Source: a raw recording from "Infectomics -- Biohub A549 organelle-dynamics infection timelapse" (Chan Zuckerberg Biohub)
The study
Live A549 human lung adenocarcinoma cells carrying fluorescent reporters were imaged in 3D over time on Mantis, a combined label-free and light-sheet microscope. With this marker the archive holds 45 Zika virus fields (MOI 5, five wells) and 9 uninfected control fields (one well). Fields of one well can overlap, so they are not independent replicates.

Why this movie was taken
It is one field of Zika well A3 in a collection made to follow organelles during infection; it was not chosen for what it shows. Left: fluorescence, green = SEC61B (endoplasmic reticulum), magenta = pAL17 (viral infection reporter). From general knowledge, not the record, such flavivirus sensors are anchored in the endoplasmic reticulum and move into the nucleus when cut by the viral protease. Right: label-free phase of the same field, one plane. 57 frames, 30 min apart, from 5 h to 33 h after infection (taking the archive's hours post perturbation as the first frame); 9 frames are empty and black. 0.260 µm per pixel. Fluorescence is a projection that may not span the full cell depth, shown with gamma 0.7 and fixed contrast; bright parts can saturate. Bleaching, drift and focus are uncorrected.

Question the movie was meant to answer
Do the endoplasmic reticulum, the location and brightness of the reporter, and the shape and number of the cells change over this period, and if so when and in which cells?

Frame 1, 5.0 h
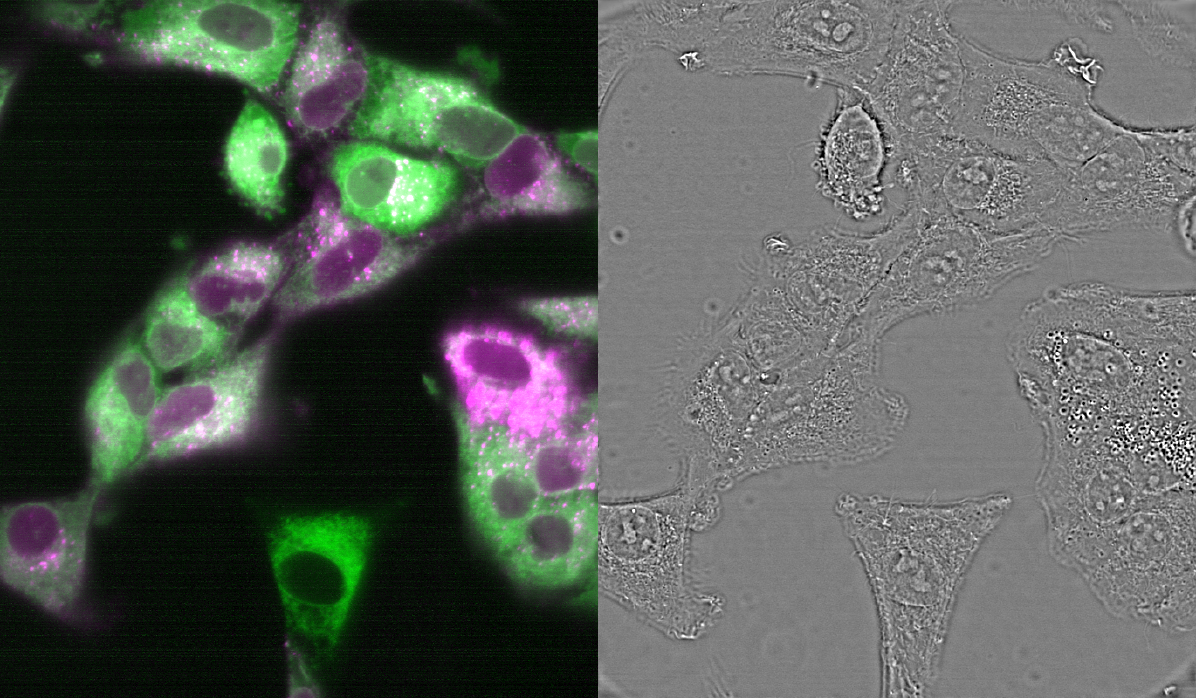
These are A549 lung epithelial cells, whose endoplasmic reticulum (ER) makes membrane and secreted proteins. Zika virus takes over this organelle: its RNA is translated there as one polyprotein, which the viral NS2B-NS3 protease helps cut, and in other work replication compartments form from remodelled ER, often beside the nucleus. SEC61B, a translocon subunit, marks the ER. If pAL17 is built like other flavivirus sensors, protease cutting should move it from ER to nucleus, so the experiment tests when each cell makes that shift and whether its ER and shape change with it.

At 5 h most cells are spread and attached to neighbours, with intact nuclei and nucleoli in phase and SEC61B filling the cytoplasm and tracing some nuclear rims. One narrow cell beside the upper group is already compact with a knobbly edge, perhaps poorly attached or stressed. Expression varies widely: one isolated cell has strong SEC61B but almost no pAL17, so it could hardly report infection, while another is overloaded with cytoplasmic pAL17 near phase-dense granules, probably lipid droplets or vesicles. Many nuclei already contain some pAL17, and bright puncta, possibly lysosomes or aggregates, dot the cytoplasm. Without an earlier frame, that nuclear signal could be baseline leakage or early cleavage; only a later rise within the same cell would favour infection.

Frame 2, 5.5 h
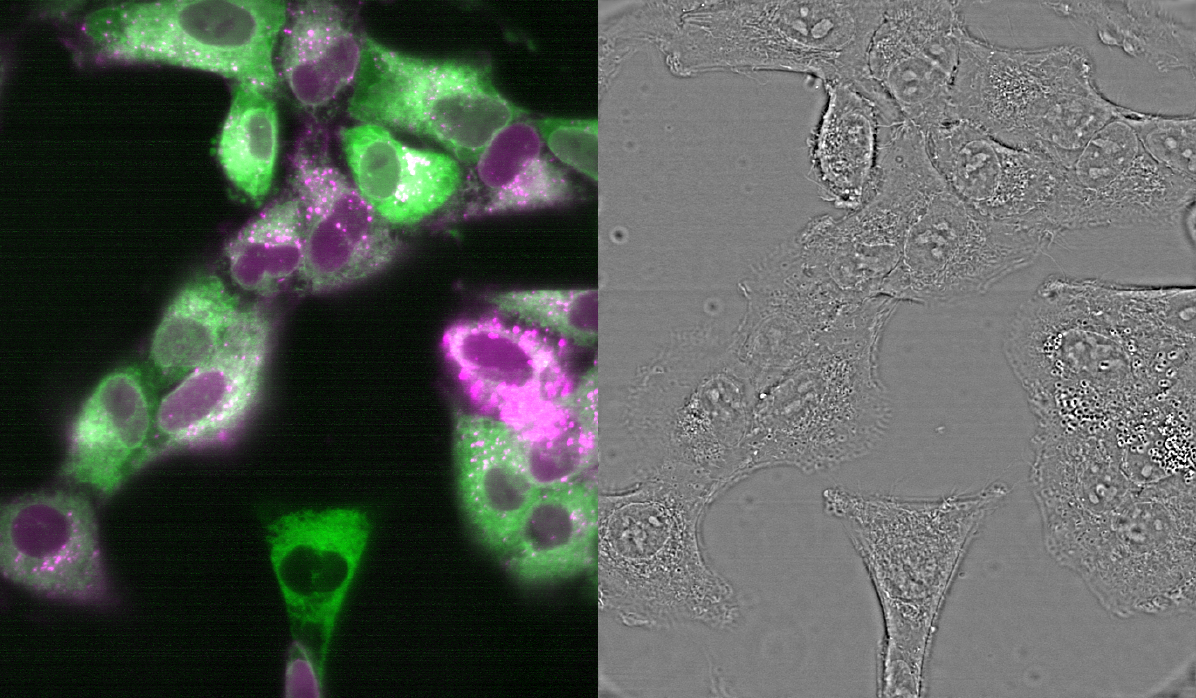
The cells are mainly crawling and rearranging, with no convincing sign of new viral protease activity. In the central strand, two cells with pAL17-filled nuclei have closed the gap between them and pulled their cell bodies away from the trio below. Phase still shows thin sheets bridging that space, so they keep spread lamellae and probably contact. The smaller of the pair has a notched nucleus that has changed outline, probably deformed by the cytoskeleton as the cell squeezes along.

The compact cell has lengthened and its tip now meets the cell above, with fewer knobs at its lower end. That favours loose attachment and re-spreading over early death.

Nuclear pAL17 follows its own cells without a clear rise. More puncta lie over one central nucleus, but in a projection they could be vesicles above it rather than reporter inside. SEC61B still fills the cytoplasm and outlines nuclei, so ER remodelling is not evident.

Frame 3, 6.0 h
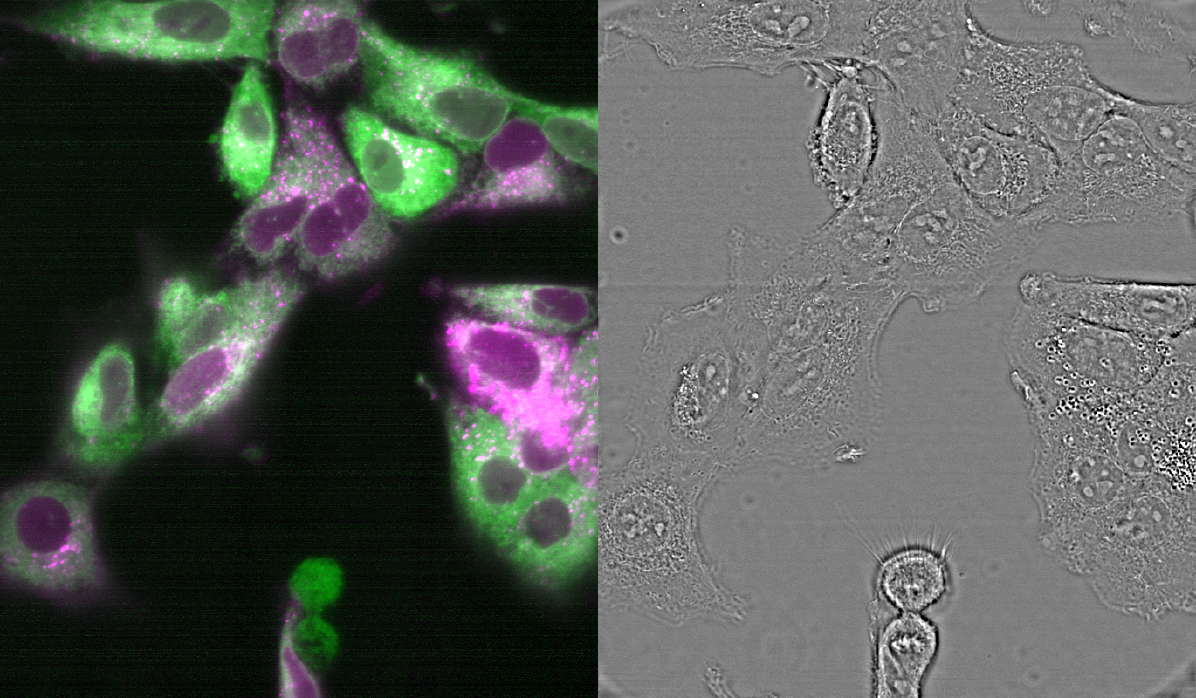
The isolated, SEC61B-rich cell has most likely divided. Within one interval its spread triangular body has become two rounded bodies joined at a narrow waist, both carrying its strong SEC61B and almost no pAL17, as sisters would. Fine retraction fibres fan from the upper one, marking where the mother was attached. Phase showed no distinct nucleoli in this cell at 5.5 h, which fits prophase, and about 30 min from there to cytokinesis is fast but plausible. Separated chromosomes are not clear, so abrupt contraction with a large bleb remains possible; re-spreading of two cells would settle it. If it is division, this cell had not been arrested by infection, though its low pAL17 cannot show whether it was infected.

Elsewhere the trio is still migrating. The cell with the pAL17-filled nucleus stretches toward the pair above, while its upper neighbour's cell body and nucleus narrow and deform, probably under crowding and traction. Nuclear pAL17 shows no convincing rise, and SEC61B no clear infection-like remodelling.

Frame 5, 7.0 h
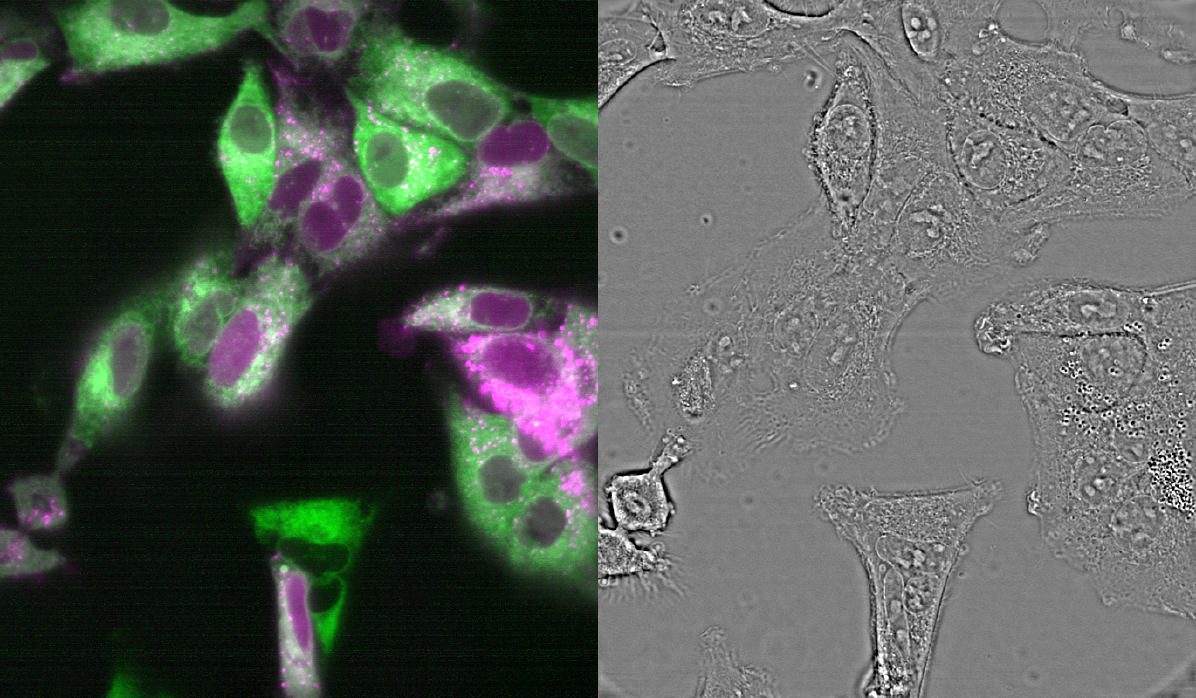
The SEC61B-rich cell did divide: the rounded pair has become two flattening sisters, each with a nucleus ringed by SEC61B, so ER membrane has resealed around the chromosomes. The upper sister's envelope was at first deeply folded inward, and its nucleus then smoothed and stretched crosswise as it spread a broad lamella. Phase again shows nucleoli.

A second division has probably followed in the cell at the lower end of the central strand. At 6.5 h its nuclear pAL17 had vanished, leaving a dark, irregular patch, and its nucleoli had gone, as expected when the nuclear envelope breaks down and chromosomes condense. By 7 h it is two compact bodies, both carrying pAL17 puncta, with retraction fibres at the lower one. Loss of nuclear pAL17 here therefore reflects mitosis, not lost protease activity; whether the sisters regain it may reveal how readily the reporter enters nuclei.

The trio keeps migrating, its leftmost cell drawn into a tail toward the dividing cell. Most non-dividing nuclei hold steady pAL17. The trio's right-hand nucleus is the exception: it has gained about a quarter since 5 h and now slightly exceeds its cytoplasm, which could be early cleavage but is still too little to separate from movement or thickening.

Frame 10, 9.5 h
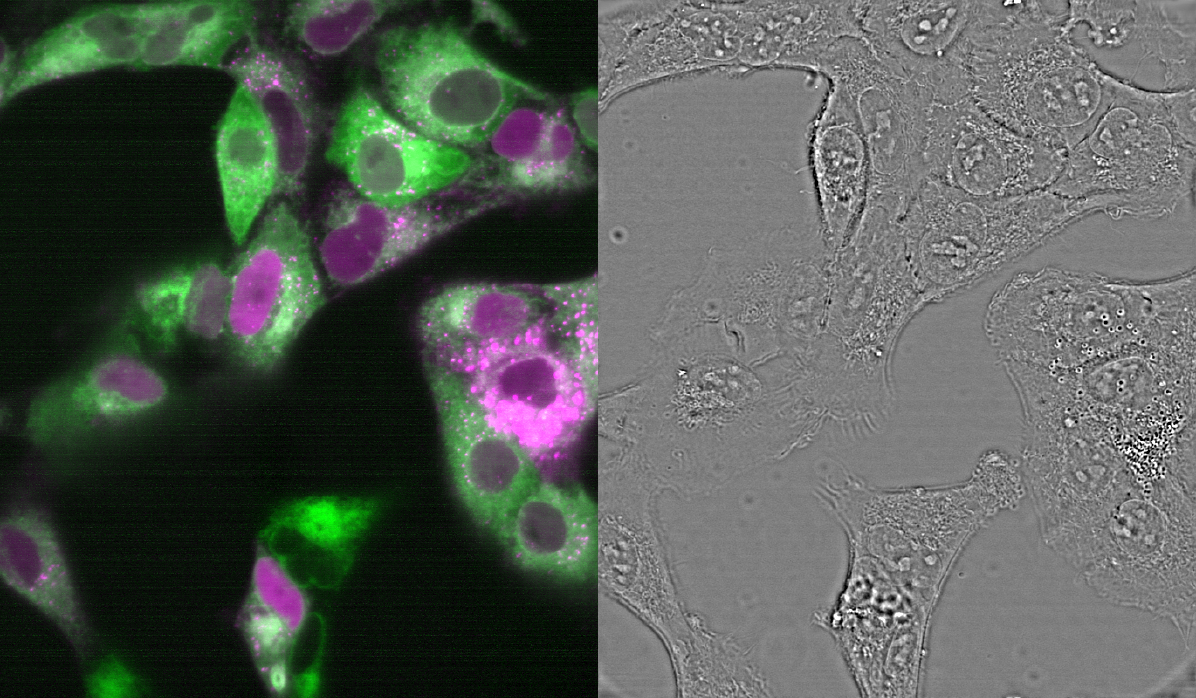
The first infection-like changes appear, in several neighbouring cells. In the narrow cell beside the SEC61B-rich sisters, nuclear pAL17 rises by about half between 6.5 and 9.5 h, from matching the cytoplasm to twice its brightness, as SEC61B gathers into a compact patch beside the nucleus and large vesicles, probably vacuoles, fill that region in phase. Protease cutting plus ER remodelling would explain this, although the cell also shortens. The right-hand cell of the central trio is cleaner evidence: its nucleus has brightened gradually since before 7 h without obvious contraction. Its neighbour's nucleus stays dim, but the cytoplasm around it pales while SEC61B condenses beside it, so there too the reporter balance tips toward the nucleus. The lower cell of the trio makes the same shift. In an uninfected field of similar age nuclei remain a little dimmer than their cytoplasm, so this fits cleavage, at about the time a comparable ER-anchored reporter begins to move in dengue infection (PMC9640912).

The second division is confirmed: by 7.5 h at least one daughter has a pAL17-filled nucleus and later spreads. Such quick recovery suggests an already soluble, nucleus-seeking pool, so refilling after mitosis is not itself new cleavage.

A third division occurs at the upper edge: the cell contracts at 7.5 h, is two by 8 h, and has re-spread as a pair by 9.5 h. Proliferation therefore continues.

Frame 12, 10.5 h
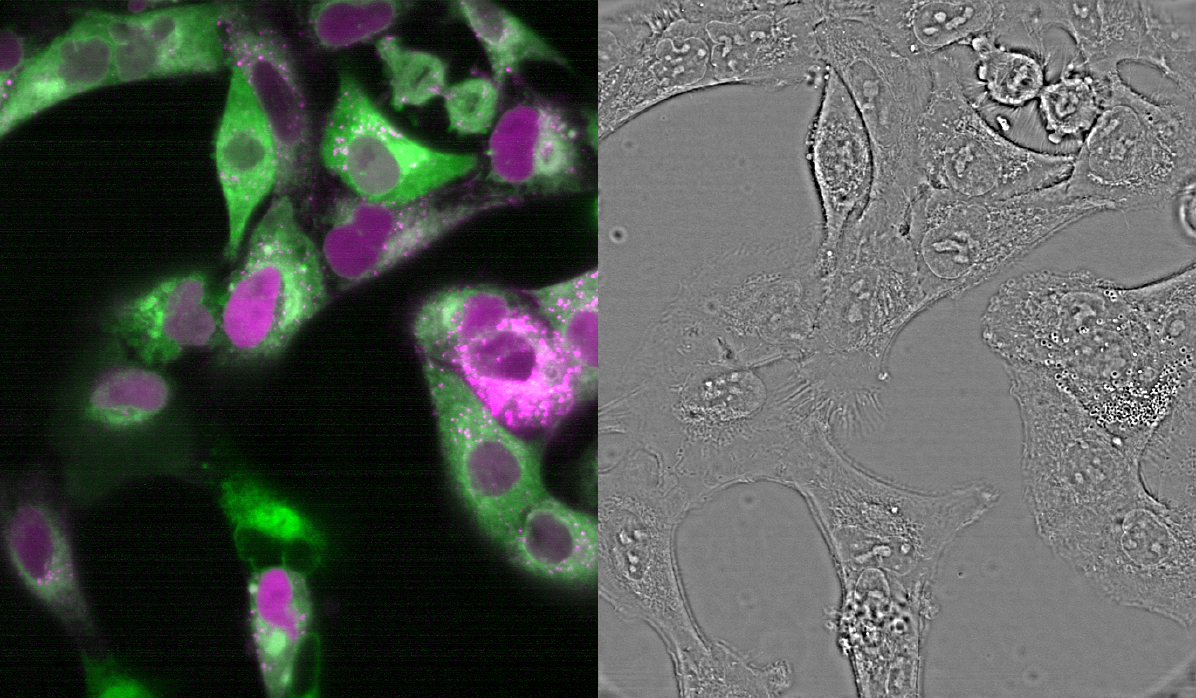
Another cell has divided, this time in the upper group, so the culture is still proliferating at 10.5 h. At 10 h its nucleus had a deep notch and its nucleoli had faded in phase, which fits late prophase, when microtubules can dent the envelope before it breaks. By 10.5 h it is two rounded, blebbing bodies joined at a waist, both with SEC61B and little pAL17. Its pAL17 stayed dimmer in the nucleus than in the cytoplasm beforehand, as in uninfected cells, so infection is neither shown nor excluded.

The two suspect cells strengthen the infection case. In the trio's right-hand cell, nuclear pAL17 is now nearly twice its 5 h level and more than twice its own cytoplasm. The vacuolated cell shows a similar rise and keeps its vesicles and compact SEC61B, while its nucleus becomes bent and pinched, probably squeezed by them. Reporter released from the ER by the viral protease is the simplest explanation, since both nuclei brighten while their cytoplasm does not.

The upper SEC61B-rich sister crawls up to the trio, its nucleus folded into two lobes by an SEC61B-lined crease. The pAL17-overloaded cell packs its puncta around a nucleus that stays dimmer than its cytoplasm, and parts from the cell below: contraction, without nuclear translocation.

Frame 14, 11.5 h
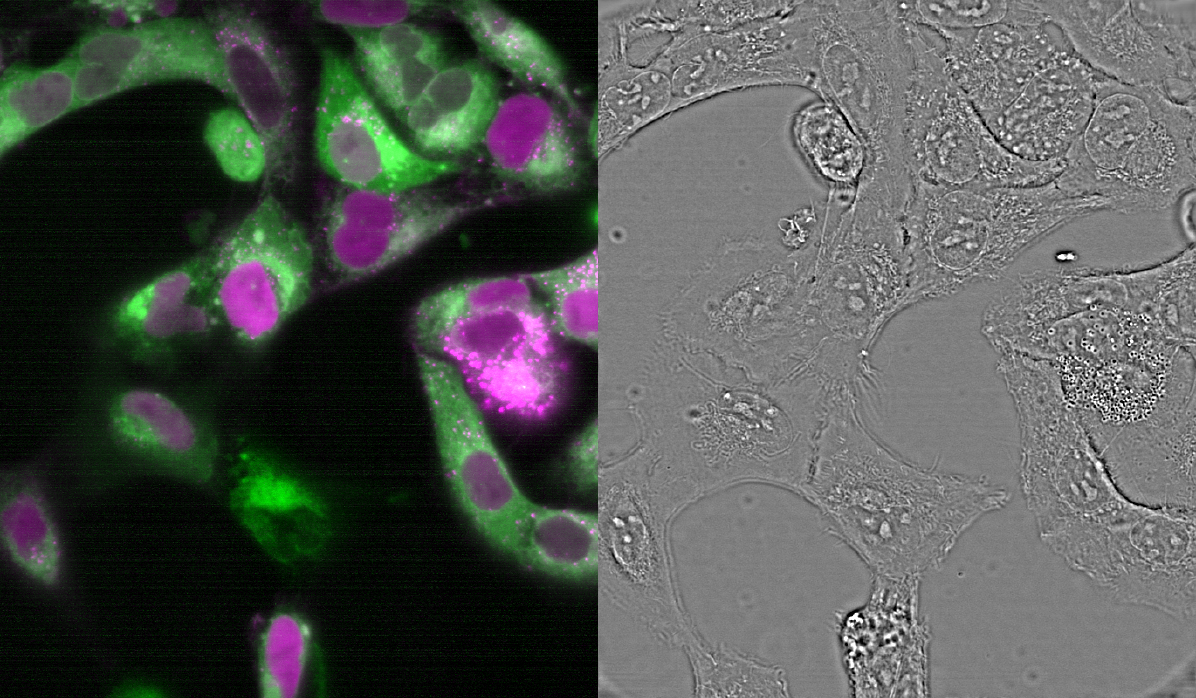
Reporter relocation is spreading beyond the first two cells. By 11.5 h nuclear pAL17 exceeds the cytoplasm in the elongated cell below the pAL17-overloaded one, where it was equal at 10 h, and about twofold in the notched-nucleus cell below the upper group and in the right-hand cell of that group. Probable protease activity is thus appearing cell by cell, while the cell beside the elongated one keeps an uninfected-like balance. The trio's right-hand nucleus levels off in brightness, but its cytoplasm keeps paling.

The spindle-shaped cell beside the upper group, suspected of loose attachment at the start, rounds up within an hour. By 11 h it has shortened and its nuclear outline has shrunk to an irregular patch; by 11.5 h it is a compact oval with no nuclear zone free of SEC61B, thin retraction fibres and a fragment left near its withdrawn tail. Mitotic entry with envelope breakdown would explain this, but so would early death. Division or fragmentation should decide.

The upper-group division is confirmed: both daughters have re-formed SEC61B-ringed nuclei by 11 h and flattened by 11.5 h, their nuclear pAL17 still low.

The overloaded cell sweeps its puncta and phase-dense granules into one mass beside a nucleus that stays dimmer, probably by contraction or inward transport. In the vacuolated cell, the nucleus slides beyond the vesicles and straightens, so its pinching was reversible deformation.

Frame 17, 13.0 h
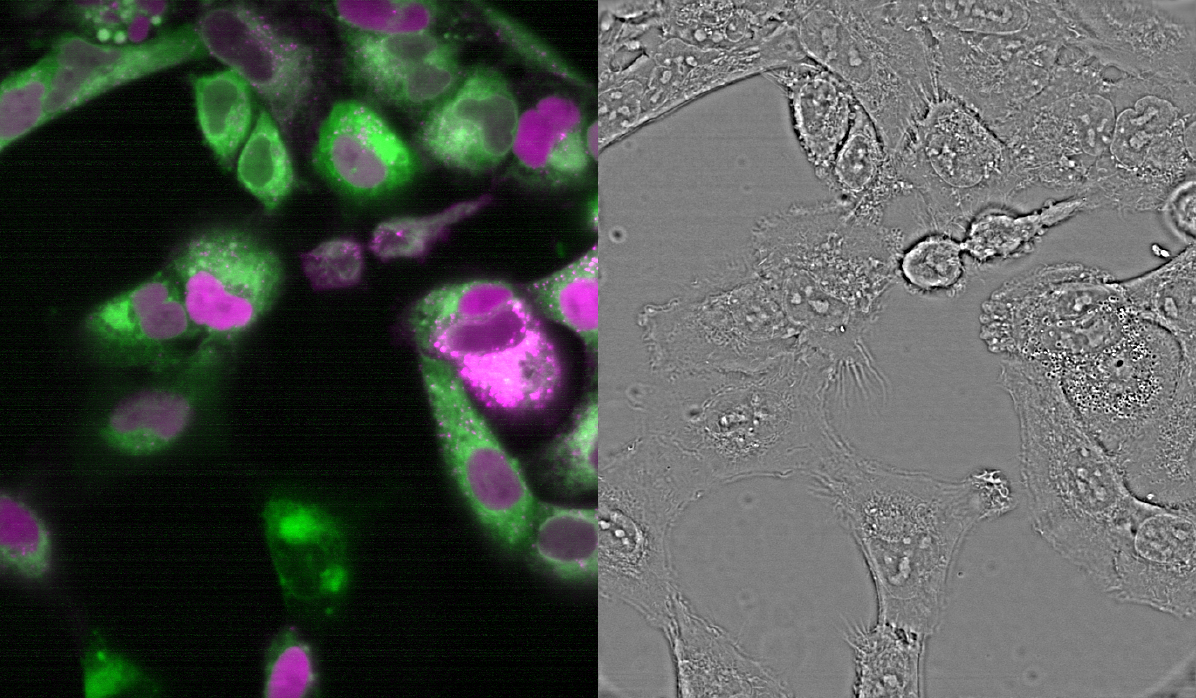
Division continues, even in a cell whose nucleus held strong pAL17. Below the upper group, that cell's notched nucleus rounds up at 12 h. By 12.5 h the nuclear pAL17 has spread thinly through a contracting cell, leaving dark patches that are probably condensed chromosomes. By 13 h it is two compact bodies, the right one still trailing a tail. Envelope breakdown releasing a soluble pool explains the loss, and shows that strong nuclear signal does not mean arrest. Re-formed nuclei would confirm two daughters.

The rounded spindle-shaped cell was dividing, not dying: it is a blebbing pair at 12 h, and both daughters have SEC61B-ringed nuclei by 12.5 h.

The pAL17-overloaded cell packs its puncta into a nearly continuous mass beside a crescent-shaped nucleus that stays dimmer, so cytoplasmic accumulation still dominates there. The nucleus just above it, in contrast, now holds more pAL17 than its cytoplasm, having brightened by nearly half since 9.5 h, as expected if cleavage has begun in that cell. The trio's right-hand nucleus bends and brightens only slightly, while its paling cytoplasm leaves it three times brighter than its surroundings. The isolated SEC61B-rich cell gathers SEC61B into dense masses at either end of its nucleus. Similar lasting masses do not form in two uninfected fields with the same marker, which favours infection over expression level, but its scant pAL17 cannot report it.

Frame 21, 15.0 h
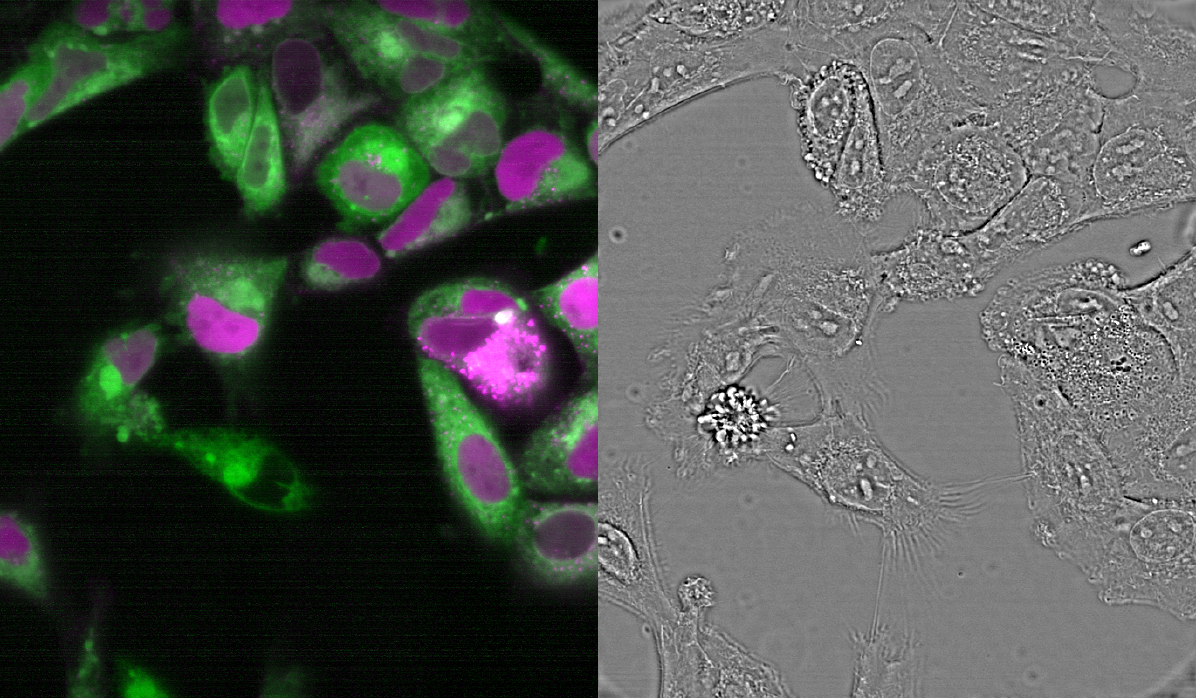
The first clear death occurs in the weakly labelled cell below the central pair. It is still spread with an intact nucleus at 14 h, but within 30 min it collapses into a cluster of blebs, with a shrunken nuclear remnant, leaving retraction fibres on its neighbours. It is smaller and fainter by 15 h. This looks like apoptosis. Its nuclear pAL17 had risen modestly by 9.5-10.5 h and stayed about twice as bright as its cytoplasm, so it was probably infected, although bystander signalling or unrelated stress could still have killed it.

SEC61B now condenses beside the nucleus in several living cells: the left cell of the pair tightens it into a ball against a notched nucleus, its pAL17-bright neighbour forms a patch, and two upper-group cells follow by 14.5-15 h. In other cells Zika gathers ER into a compact, often ring-shaped viroplasm beside a bean-shaped nucleus between 12 and 24 h (PMC8699624), so this is the most infection-like pattern so far. The reporter agrees in three of these four cells, whose nuclei are three to four times brighter than their cytoplasm. The fourth, a daughter of the 10.5 h division, is only starting to shift, so ER condensation can be visible before much reporter has moved.

The last division is confirmed: both daughters have pAL17-filled nuclei at 13.5 h and then flatten. The SEC61B-rich cell crawls up to the dying cell, trailing retraction fibres.

